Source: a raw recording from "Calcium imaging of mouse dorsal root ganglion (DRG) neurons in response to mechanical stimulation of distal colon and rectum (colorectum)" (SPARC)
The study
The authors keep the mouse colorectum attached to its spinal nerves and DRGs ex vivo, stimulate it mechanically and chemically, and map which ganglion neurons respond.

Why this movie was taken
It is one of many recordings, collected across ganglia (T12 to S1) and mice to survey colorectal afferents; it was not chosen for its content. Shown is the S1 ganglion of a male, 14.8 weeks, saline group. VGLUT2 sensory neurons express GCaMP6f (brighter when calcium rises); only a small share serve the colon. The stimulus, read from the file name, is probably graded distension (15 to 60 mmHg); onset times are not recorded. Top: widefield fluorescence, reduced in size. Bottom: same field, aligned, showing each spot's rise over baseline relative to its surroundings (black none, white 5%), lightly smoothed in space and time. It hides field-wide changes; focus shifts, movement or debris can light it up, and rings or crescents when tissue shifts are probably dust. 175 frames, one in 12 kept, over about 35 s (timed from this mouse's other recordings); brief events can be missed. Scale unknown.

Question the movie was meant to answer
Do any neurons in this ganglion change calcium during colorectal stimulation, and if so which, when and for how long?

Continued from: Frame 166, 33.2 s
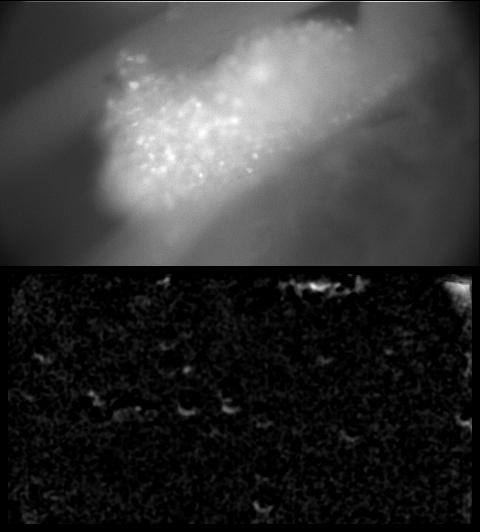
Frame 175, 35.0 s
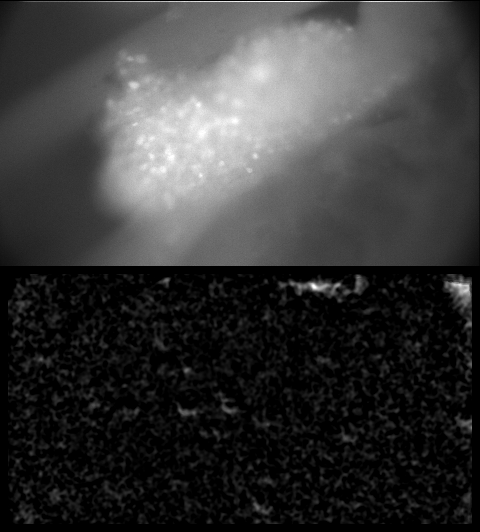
The neuron in the upper part of the packed end holds a low calcium rise instead of finishing its recovery. Its compact spot dims at 33.8 s, recovers modestly by 34.2-34.4 s and is weaker again at 35.0 s, while the nearby dust crescents stay nearly steady. Sparse spiking probably keeps topping up soma calcium, though these changes are close to flicker and the last frame is noisier. The recording ends before this activation, now about 10 s past its steep climb and over 6 s past the last release, is over.

The weakly firing neuron on the hazier end's lower margin fades to background by about 34.4 s, the corner-cluster neuron stays quiet, and the debris patches disperse.

Overall, four neurons show probable calcium rises on separate schedules, against four successive, growing pulls on the ganglion that probably mark the distension steps. The corner-cluster cell rose at the start of the first two, and the upper packed-end cell rose most in the last but also between and after pulls. The lower-margin cell rose late in three pulls and once more afterwards, and the upper-margin cell followed none. Stretch probably drove or helped drive some of this, on top of ongoing firing.

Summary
Sensory neurons in the S1 ganglion send axons to peripheral tissues. When stretch makes an ending fire, spikes can invade the soma and open calcium channels, and GCaMP6f brightens until pumps and buffers clear the calcium. The ganglion was pulled aside four times, each time further, for about 5 s: 3.6-8.2, 10.1-14.9, 16.5-21.1 and 23.0-27.8 s. This matches the published series of 5 s steps at 15, 30, 45 and 60 mmHg (PMC6513768), so gut inflation probably caused it. Most neurons stayed quiet. A corner-cluster neuron rose weakly with the first pull and strongly with the second, held to 16.3 s and faded by about 21 s. An upper packed-end neuron rose faintly at 12.3 s, clearly at 15.9-19 s and 19.5-22.3 s, then most strongly from 23.3 s until the end. A lower-margin cell rose around 7-11, 13.5-18 and 27-34 s. An upper-margin neuron was already raised at 0.0 s and faded from 11 to about 17 s. Border bands and crescents were displacement.

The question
The movie answers it largely, if the pulls mark distension. Four neurons probably changed calcium. The corner-cluster cell is the best candidate for a distension response: onset within about 0.2 s of two pulls (3.6 and 10.3 s), though with none at the stronger third and fourth. The upper packed-end cell (16.7, 21.1, 25.5 and 35.0 s) rose most in the largest pull, but one rise began in a pause and the last outlasted release by over 6 s. The lower-margin cell (8.7, 15.5, 31.4 s) rose late in three pulls and again after the last, so its link is weak. The upper-margin cell ignored the pulls. Rises lasted from about 1.5 to more than 11 s. No large group was recruited. Pressure itself was not recorded, and weak or deep responses may be missed.

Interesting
1. The ganglion's movement carries the stimulus timing: four growing 5 s holds, matched in a second distension recording of this ganglion but not in its shear recording, which shows fast jerks. My confidence is fairly high for the timing and lower for the exact pressures. A synchronised pressure trace would test it.

2. The corner-cluster neuron answered the two weaker steps and then stayed silent through the two stronger ones. Adaptation, fatigue or defocus could explain it; the two onsets are secure, the cause is not. Repeating the steps in random order would separate pressure coding from history.

3. The upper packed-end neuron may be a high-threshold afferent with an after-discharge, or a cell bursting about every 4.4 s (12.3, 16.7, 21.1, 25.5 s) whose bursts stretch strengthens. My confidence in either is low. Longer unstimulated baselines, a smooth-muscle relaxant and single-unit recording would decide between them. Retrograde tracing from the colon would show whether these cells serve it.

